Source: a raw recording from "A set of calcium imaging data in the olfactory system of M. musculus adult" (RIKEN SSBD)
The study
In vivo two-photon GCaMP imaging at several levels of the adult mouse olfactory system, comparing activity during nasal airflow and during odors at several dilutions. Narrow strips were scanned at about 28 Hz to follow single sniff cycles.

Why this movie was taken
It is one trial of an odor series in a tracheotomized living mouse, with GCaMP3 in olfactory bulb mitral/tufted cells (dendrites in glomeruli, inferred). Odor: butyric acid 1:100 (inferred from the file label), for 12 s; artificial sniffing, one cycle per 0.6 s (inferred). Stimulus times are not recorded; onset at about 55 s is inferred from other trials of the series, so offset would be near 67 s. Both panels show the same 457 x 24 µm strip. Top: fluorescence (gray). Bottom: dF/F against the mean of 48-53 s (black no change; red +30%, yellow +80%, white +150% or more; blue -25%, cyan -50%). 260 frames, 0.108 s apart, each the mean of 3 scans, cover 48.0-75.9 s of an 81 s recording. 4 µm blur in dF/F; no motion or bleaching correction.

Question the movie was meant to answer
Does fluorescence in this strip change around the odor period, where, when and in which direction, and does any change follow the sniff cycle?

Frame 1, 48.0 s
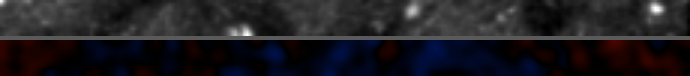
Mitral and tufted cells, the output neurons of the olfactory bulb, are at baseline here, driven by artificial sniffing but about 7 s before the inferred odor. Each typically sends an apical dendrite into one glomerulus, where it receives glutamate from sensory axons that share one receptor type, while periglomerular and short-axon cells shape that input through inhibition. Calcium entering during spikes and synaptic drive brightens GCaMP3, which reports activity with a lag of a few hundred milliseconds. In other work, airflow alone can pace these cells, partly because sensory neurons respond to mechanical force; odor can then excite some glomeruli and suppress others.

The strip shows diffuse, moderately fluorescent patches, probably glomerular dendritic tufts, separated by darker gaps that may be vessels or periglomerular space. A few compact bright spots could be tufted-cell bodies or thick dendrites with high resting signal. Calcium is close to its reference level: both ends sit slightly above it and the middle slightly below, all weak. This could be one phase of the 0.6 s sniff cycle, slow spontaneous drift, slight tissue movement or noise; one frame cannot separate them. Butyric acid will test which tufts depart from this state, in which direction, and whether they stay locked to sniffing.

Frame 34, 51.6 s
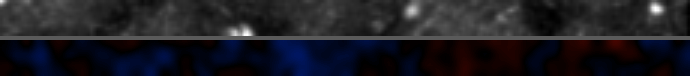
The mitral and tufted cells are at rest but already follow the airflow: about 3 s before the inferred odor onset, small calcium pulses repeat every 0.6 s in several parts of the strip. The textured patch beside one compact bright spot swings about 4% either side of its mean and the tissue beyond the dark gap about 5%, nearly together, with peaks near 48.4, 49.0, 49.6, 50.3, 50.8 and 51.4 s. The middle swings by a similar amount out of step, peaking about 0.2 s earlier. The two far-end regions hardly pulse, apart from one brief rise along a narrow process near 48.5 s.

In other work, sensory axons, tufted cells and mitral cells all lock to the sniff without odor, the two output types at different phases (PMC7378796). Different inputs or cell types could therefore set these offsets. Photon noise cannot keep such a regular beat, and the bright spots move sideways by only 0.1 to 0.2 µm per cycle, too little to create it. Slight axial movement remains possible, although a single shared motion fits opposite phases poorly.

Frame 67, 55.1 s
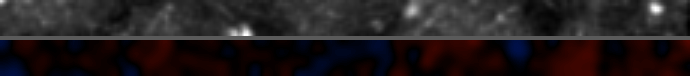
The mitral and tufted cells have not yet shown an odor response; their airflow-paced pulses simply continue for six more cycles. The textured patch peaks near 52.0, 52.6, 53.3, 53.8, 54.5 and 55.0 s at about +5%, the tissue beyond the dark gap follows it almost exactly, and the middle still peaks about 0.2 s earlier, reaching about +6 to 7% at 52.4 and 54.8 s. The broad patches that seem to brighten and darken between moments are these pulses, so neither the middle's dips nor the rises beyond the gap report inhibition or early odor.

The far-end regions wander by a few percent with little pulse, so airflow probably drives their glomeruli weakly. The inferred odor onset is only now arriving, and odor transport, receptor transduction and GCaMP3's rise should all delay a signal. Silence here says nothing about whether these glomeruli respond to butyric acid.

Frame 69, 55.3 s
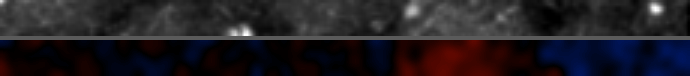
One glomerular tuft may now be starting to respond: the mitral and tufted dendrites between a compact bright spot and the dark gap rise together, from near reference at 55.2 s to roughly +10% at 55.3 s. The rise largely fills this textured patch and stops near its borders, as expected if dendrites sharing one glomerulus receive a common burst of sensory input. Its timing fits the inferred butyric acid onset. It also comes at the trough of this tuft's airflow pulse, about 0.3 s before the next peak was due, so ordinary airflow is a poor explanation. A spontaneous burst remains possible until the rise persists or repeats.

Beyond the dark gap, the tissue slips from about +4% at 55.1 s to about -5% at 55.3 s. This is the usual depth and timing of its airflow trough, so lateral inhibition from the rising tuft need not be invoked.

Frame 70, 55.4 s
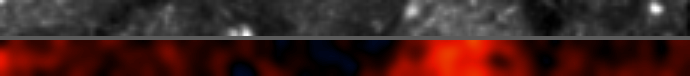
The mitral and tufted dendrites of one glomerulus are now responding strongly: calcium in the tuft beside the compact bright spot climbs from about +10% to roughly +30 to 40% in a tenth of a second, and the tuft brightens in raw fluorescence too. This is several times its airflow pulse and comes about 0.2 s before that pulse was due to peak. The steep, nearly tuft-wide rise suggests a synchronous volley from its sensory axons, probably the first inhaled butyric acid, amplified by dendritic spikes and glutamate shared within the glomerulus. The sub-regions that led at 55.3 s are still the strongest, perhaps the more strongly driven dendrites.

Tissue at the far end of the strip also rises, weakly over most of its extent but to near +30% at the very edge, possibly a second glomerulus with a later or weaker input. The middle stays near reference, so a strip-wide artifact is unlikely.

Beyond the dark gap, calcium turns from its airflow trough to about +6%, slightly ahead of the usual rise, so a response may be starting there too.

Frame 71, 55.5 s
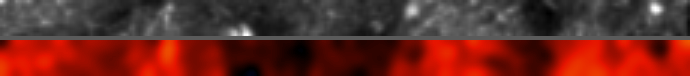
Butyric acid, or the first sniff carrying it, is now probably recruiting several groups of mitral and tufted dendrites. Beyond the dark gap, tissue near reference at 55.4 s jumps to about +30 to 40% within a tenth of a second and brightens in raw fluorescence. At the far end, the weak rise strengthens to about +20 to 40%, strongest along a narrow process-like streak. The first tuft has stopped climbing and eased slightly, while the middle rises only weakly.

This staggered order suggests separate glomeruli with different latencies, as known elsewhere when receptor sensitivity or local inhibition differs. The rise beyond the gap falls in the same part of the cycle as its airflow pulse but is many times larger, whereas the first tuft fired early. Ordinary airflow cannot explain volleys of this size. Axial movement is a weaker explanation too, because the middle barely joins in and the compact bright spots change little; those cells may be undriven, or their indicator nearly saturated.

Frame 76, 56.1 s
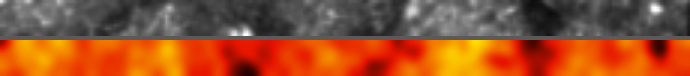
The strip is now in a broad but staggered response to what is probably butyric acid, with the glomerular tufts following different parts of the sniff cycle. The far-end streak climbs to nearly +90% by 55.8-55.9 s, then eases. The middle, near reference at 55.5 s, reaches about +70% locally by 55.9 s and then declines, so those dendrites were late rather than undriven, as the last note allowed.

The first tuft dips slightly by 55.6 s and then climbs steeply to about +70% at 56.0 s, roughly 0.6 s after its first jump. Tissue beyond the gap peaks near 55.7 s, falls until 56.0 s and rises again at 56.1 s, also about one cycle after its first jump. The odor response thus takes over the 0.6 s beat that airflow had already set: each inhalation probably delivers a new, larger sensory volley onto calcium signal not yet cleared. Two volleys are still few. The different phases, and compact bright spots that barely change, argue against movement. Sensory affinity or local inhibition may set the delays.

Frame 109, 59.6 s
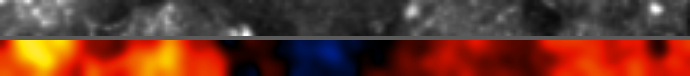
The glomeruli now diverge: while butyric acid is probably still present, some mitral and tufted dendrites stay excited and others turn to suppression, with the excited ones pulsing at every sniff. The far-end patch holds at about +50 to 70% on average, locally near +90%, and the streak pulses between roughly +65 and +85% before easing late. In the first tuft, successive sniff peaks shrink from about +50% at 56.6 s to +20% at 59.6 s, with troughs below +10%. Tissue beyond the dark gap swings between about +35 and +65% each cycle, its peaks hardly fading; the low value at 59.6 s is only a trough.

The middle gives a small second volley near 56.5 s, reaches baseline by about 57.5 s and goes below it from about 58.0 s, averaging -6% by 59.6 s and locally about -10%. Its airflow pulse of about 4% has also vanished. Indicator decay could explain the first fall, but the lost pulse and undershoot suggest that local inhibition now blocks even its resting drive; receptor adaptation could contribute. Bleaching or axial movement fits poorly with such a local change beside stable bright spots.

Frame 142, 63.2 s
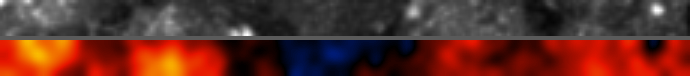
The mitral and tufted cells have settled into a divided steady state, some excited afresh at each sniff and others suppressed, while butyric acid is probably still present. The first tuft repeats almost the same pulse every 0.6 s, from about +5% to +25%, its earlier decline over. Tissue beyond the dark gap peaks about 0.15 s later, swinging between roughly +25 and +55%. The far-end streak peaks about 0.4 s after the first tuft, and its level falls from roughly +60% to +45%. The far-end patch pulses weakly and eases from about +60% to +45% on average. Receptor adaptation or GABA-B inhibition of sensory terminals could cause this slow fade beneath a renewed drive.

The middle stays about 5 to 10% below baseline throughout, although its edges waver, and shows no sniff pulse. Suppression has now lasted about 5 s, which favours continuing inhibition over a brief undershoot after the first volley.

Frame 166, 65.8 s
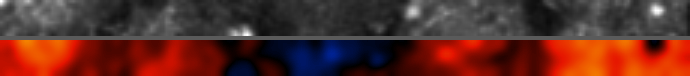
The excited mitral and tufted dendrites keep pulsing with every sniff, and each glomerulus holds its own place in the cycle. The first tuft rises from near +6% to about +25% without fading from sniff to sniff. Tissue beyond the dark gap follows about 0.15 s later, a quarter cycle, its peaks easing from about +55 to +45%. The far-end streak comes about 0.4 s after the first tuft, its peaks easing from about +50 to +40%.

These lags repeat the order of the first volleys, so they are probably set by sensory affinity and local inhibition. They also differ from the resting state: the first tuft now peaks about 0.13 s earlier in the cycle than its airflow pulse did, while tissue beyond the gap keeps nearly its old timing. Butyric acid thus seems to advance one glomerulus rather than simply enlarge its airflow rhythm. Different phases argue against shared airflow-driven movement.

The middle stays about 5 to 10% below baseline at every phase, consistent with continuing inhibition, and a neighbouring compact bright spot now dips weakly too.

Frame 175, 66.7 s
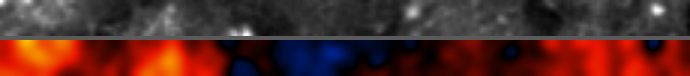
The mitral and tufted dendrites stay locked to the sniff in the last second before the inferred offset: over about one and a half cycles, the three excited regions each repeat near the 0.6 s period at different phases. The first tuft is high at 65.7 and 66.3 s (about +25%) and falls close to baseline at 66.1 and 66.7 s. Tissue beyond the dark gap peaks near +45% on average at 65.9 and 66.5 s. The far-end patch and streak peak together, also near +45%, at 66.1 and 66.7 s, when the first tuft is lowest.

Each sniff thus probably repeats the original sequence, with the first tuft leading and the far end last, on top of a maintained response in the latter two regions. The first tuft's falls are fast for GCaMP3, so slight sniff-paced axial movement may sharpen them, although the bright spots stay steady.

The middle remains about 5 to 10% low throughout and has not regained the small pulse it showed with airflow alone, so any inhibition there looks tonic. No odor offset is visible yet.

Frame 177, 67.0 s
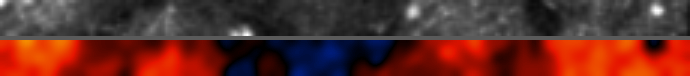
Another sniff is now driving the mitral and tufted dendrites in the same order as before, so the glomeruli are still receiving paced input at the inferred butyric acid offset. The first tuft leads, jumping within a tenth of a second from about +10% to +25%. It holds near that level at 67.0 s, while tissue beyond the dark gap first dips to about +20% and then rises steeply to about +40%. These rises come about 0.6 s after the previous ones, extending the sniff-locked sequence by one cycle.

The far-end streak meanwhile fades from about +45% to +30%, and the nearby patch only slightly, probably because calcium and GCaMP3 signal decay between their later volleys. The middle stays about 7% low, so its probable inhibition has not lifted.

This volley may still carry odor inhaled before offset, and airflow could contribute; the coming cycles should show which part depends on butyric acid.

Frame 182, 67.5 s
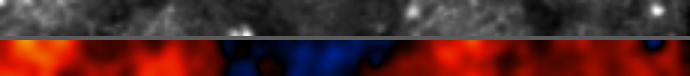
The mitral and tufted dendrites complete another sniff cycle with the same sequence, so paced drive has not visibly weakened at the inferred butyric acid offset. Calcium signal in the first tuft falls from about +25% to near baseline by 67.3 s and is back near +27% at 67.5 s. Tissue beyond the dark gap peaks near +47% on average at 67.1 s and drops to about +20% by 67.4 s. The far-end patch and streak peak around 67.3 s, then ease as the first tuft rises again. Each peak comes about 0.6 s after its predecessor.

The bright spot beside the first tuft was not as steady as earlier notes held: near 67.3 s it shows paired darkening and brightening at its edges, a shift of roughly 1 µm. Movement probably sharpens the first tuft's trough, but explains the broad, staggered pulses poorly.

The middle stays about 5 to 8% low, so its probable inhibition persists. Residual odor or airflow could sustain these pulses.

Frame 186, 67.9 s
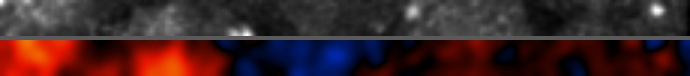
The mitral and tufted dendrites beyond the dark gap have largely missed a sniff volley, the first sign that drive from butyric acid is probably fading. They were due to peak near 67.7 s but reach only about +20%, against roughly +47% one cycle earlier, and by 67.9 s fall close to baseline. The absent rise says more than the fall, since indicator decay alone cannot explain it.

Other glomeruli have not lost drive in the same way. The first tuft fires on schedule near 67.5 s, then declines to about +5 to 10%, its usual trough at this phase. The far-end streak climbs from about +25 to roughly +34%, also on time, while the nearby patch eases slightly to about +32%.

Falling odor concentration may drop below threshold first where sensory affinity is lower, with airflow or residual odor sustaining other inputs. One weak volley is not proof; the first tuft's next rise, due near 68.1 s, will test this. The middle remains about 8% low, so its probable inhibition outlasts the inferred offset so far.

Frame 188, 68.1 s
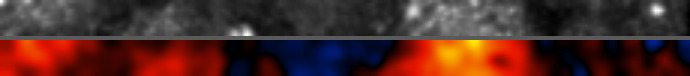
The first tuft's mitral and tufted dendrites pass the test set in the last note: the next sniff volley arrives on schedule, and it is stronger than any of their recent ones. Their calcium signal jumps from about +5 to 10% to roughly +40 to 50% within a tenth of a second, then reaches about +60 to 75% at 68.1 s, roughly double the previous peaks. The tuft brightens in raw fluorescence while the compact bright spots hold place, so movement is a poor explanation. A small pocket inside it rises less, perhaps weakly driven dendrites or an unlabelled cell.

So drive is not simply fading, as the missed volley beyond the dark gap suggested. With odor probably falling, sensory axons may be recovering from adaptation, or inhibition from odor-driven neighbours may be lifting; an airflow change at valve switching is also possible.

Tissue beyond the gap stays near baseline, though its turn comes later. The far-end patch and streak ease, and the middle remains about 10% low.

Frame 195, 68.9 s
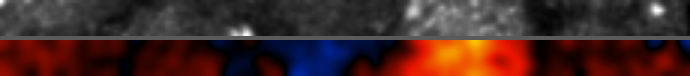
The first tuft's mitral and tufted dendrites keep firing strongly after the inferred butyric acid offset, while the other excited glomeruli lose their odor drive. Calcium signal in this tuft falls from about +60 to 75% to roughly +20% by 68.5 s, then jumps back within two tenths of a second to slightly above its former peak and eases again by 68.9 s. The peaks are about 0.6 s apart, so two successive sniffs now drive it at more than twice the late-odor level.

The far-end patch and streak were due to peak near 68.5 s but instead fade to about +10%, as expected from indicator decay without a fresh volley. Tissue beyond the dark gap shows weak ripples of a few percent, close in size and timing to those before the odor, so airflow alone may be driving it again.

Before the odor, airflow moved the first tuft only about 4% either side of its mean, against swings of some 40% now, so an unchanged response to airflow is unlikely. Falling odor may let sensory axons recover from adaptation or spike block. In other work, some mitral and tufted cells respond selectively to a drop in concentration (PMC6397952). The middle is still about 8% low, so inhibition has not lifted everywhere. The neighbouring bright spot dims and recovers with the tuft: it may be active too, or slight axial movement may exaggerate the swing.

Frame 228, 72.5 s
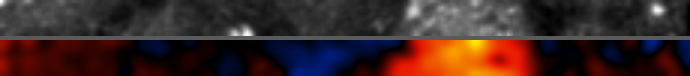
The first tuft's mitral and tufted dendrites stay strongly excited about 5 s after the inferred butyric acid offset, pulsing at every 0.6 s sniff as the other odor responses die away. Their sniff peaks reach about +70% on average at 69.3 to 71.2 s, locally +80 to 90%, and ease to about +66% by 72.4 s, with troughs near +30%. The weakly responding pocket stays in place. This looks like a prolonged post-odor response, probably as falling concentration relieves sensory adaptation or inhibition; lingering odor could also feed a high-affinity glomerulus. The tuft still peaks about 0.1 s earlier in the cycle than before the odor, so it has not simply returned to its airflow rhythm.

Tissue beyond the dark gap, by contrast, has resumed the airflow pattern: pulses of about 4% either side of baseline at their pre-odor phase. The far-end patch stays near +10% and the streak approaches baseline. The middle remains about 8% low, its airflow pulse barely visible. Inhibition outlasting the odor, perhaps now recruited by the active tuft, is plausible; slow drift deserves some weight, because the isolated bright spot has crept by nearly 1 µm.

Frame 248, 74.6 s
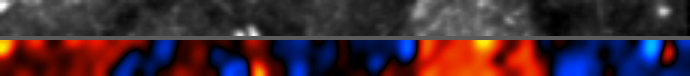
The first tuft's mitral and tufted dendrites are still pulsing about 6 s after the inferred butyric acid offset, but with slowly shrinking peaks. Their calcium signal peaks near +60% on average at 72.9 s, falls to about +22% by 73.3 s, returns to +54% at 73.5 s, drops to about +25% at 73.9 s and recovers to +53% by 74.2 s, continuing the 0.6 s rhythm of 68.1 s. Each sniff thus probably still drives this glomerulus, through lingering odor or airflow acting on more excitable axons, as that extra drive wanes.

Tissue beyond the dark gap keeps its small airflow pulse of about 3 to 4%, now riding slightly below baseline. The far-end patch stays near +5 to 10% without clear pulses. The middle remains about 5 to 9% low.

At 74.6 s all the compact bright spots shift together by roughly 4 µm along the strip: the brain has moved. The far end's apparent jump and the new dark-bright pairs there are therefore not evidence of activity.

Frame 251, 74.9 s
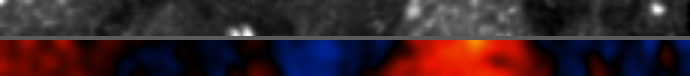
The first tuft's mitral and tufted dendrites fire another sniff volley, even as the brain settles back from its brief movement. Their calcium signal climbs from about +40% to roughly +54% at 74.7 s, eleven 0.6 s cycles after the 68.1 s peak, then falls to about +35%. The bright spots have nearly regained their positions by 74.8 s and hold still to 74.9 s, so the continuing fall is probably calcium and indicator decay rather than movement. This peak matches the previous two, although the remaining displacement of about 3 µm makes its exact size uncertain.

The far end's jump collapses to about +12%, and the dark-bright pairs beside the spots largely vanish, confirming that both came from movement. The middle is again coherently about 10% low once realigned. Lateral shift therefore does not explain it, leaving lasting inhibition, axial drift or bleaching, though bleaching should not spare the tissue beside it. Tissue beyond the dark gap stays near or slightly below baseline, still rising and falling with the sniff.

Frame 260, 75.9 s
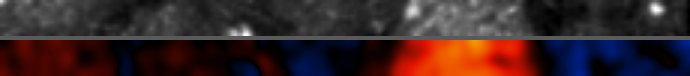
The first tuft's mitral and tufted dendrites still follow each sniff about 9 s after the inferred butyric acid offset. Their calcium signal falls to about +22% by 75.2 s, rises to roughly +47% at 75.3 to 75.4 s, declines to near +20% by 75.7 s and climbs again to about +46% at 75.9 s. The peaks are lower than the +54% of recent cycles, so the post-odor drive is probably waning slowly. Lingering odor or a fading change in this glomerulus's excitability could sustain it.

Tissue beyond the dark gap still pulses weakly, from about -8% at 75.2 s to -2% at 75.5 s and -9% at 75.8 s, as expected from airflow alone. The far-end patch stays near +10% without a clear pulse. The middle's dip shrinks to about 2 to 4% on average by 75.7 to 75.9 s. Inhibition may be lifting, but this is a brief change within the flicker, and the tissue shifts slightly at the very end. The strip thus ends with one glomerulus still strongly sniff-locked, one back to its airflow rhythm, and recovery elsewhere incomplete.

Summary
Mitral and tufted dendrites in each glomerulus receive paced input from sensory axons sharing one receptor type, and local inhibition shapes their output; GCaMP3 reports the resulting calcium. Before the inferred odor, at 48-55 s, calcium already pulsed every 0.6 s by about 4 to 6% either side of baseline in the first tuft, beyond the dark gap and, out of step, in the middle. At 55.3-55.5 s, probably with the first inhaled butyric acid, the first tuft rose far more strongly, followed by the far end and tissue beyond the gap. The middle joined late, reaching about +70% locally at 55.9 s, then fell below baseline from about 58 s, stayed mostly 5-10% low and lost its airflow pulse. Through the odor the first tuft, tissue beyond the gap and the far-end streak pulsed at every sniff in a fixed order. First-tuft peaks shrank from about +70 to +25%, and the far end faded slowly from about +70 to +45%. After the inferred offset near 67 s, tissue beyond the gap missed its volley (67.7 s) and returned to small airflow pulses, and the far end faded. The first tuft instead strengthened at 68.1 s, reached about +70% at 69-71 s and still pulsed, at about +46%, at 75.9 s.

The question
Largely answered. Fluorescence clearly changes around the inferred odor period, differently by region: a staggered rise at 55.3-56.1 s, sustained pulsing excitation at the far end and beyond the gap, excitation then a dip in the middle (58 s onward), and a post-odor increase in the first tuft (68.1-75.9 s). Pulses repeat every 0.60 s before, during and after the odor, as the artificial sniff should. The 12 cycles before the odor serve as an airflow control, and their pulses are far smaller than the odor volleys. Three repeat trials show the same sequence. Without a recorded sniff trace, stimulus times or a full air-only trial, neither locking to inhalation nor odor causation is strictly proven. Lateral movement, apart from 74.6 s, is too small to make the pulses; axial movement cannot be excluded and might contribute.

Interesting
1. The first tuft responds more strongly after the inferred offset than during the late odor. Falling concentration may relieve sensory adaptation, spike block or inhibition; lingering odor is an alternative. The increase repeats in all four trials, its cause uncertain. Test with a concentration series, a photoionization detector at the nose, and imaging of sensory axon terminals.

2. Odor changes the timing of one glomerulus. With airflow alone the first tuft and tissue beyond the gap peak nearly together; during butyric acid the first tuft peaks about 0.13 s earlier while tissue beyond the gap barely shifts, in all four trials, and the far end comes last. Such odor-specific phase shifts could carry odor identity. Fairly sure of the shift, less of its cause, because a larger, sharper volley also moves the peak. Test by varying concentration and sniff rate with the airflow recorded and a faster indicator.

3. The middle switches from excitation to suppression within about 2 s, and its airflow pulse falls from about 4% to below 0.5% while other regions keep pulsing. The same loss occurs in all four trials and neighbouring tissue does not dim, so bleaching is unlikely. This could be inhibition by periglomerular, short-axon or granule cells, or adaptation or spike block of its sensory axons. Test with blank trials, a calcium-insensitive reference label, sensory axon imaging, and local GABA receptor block.

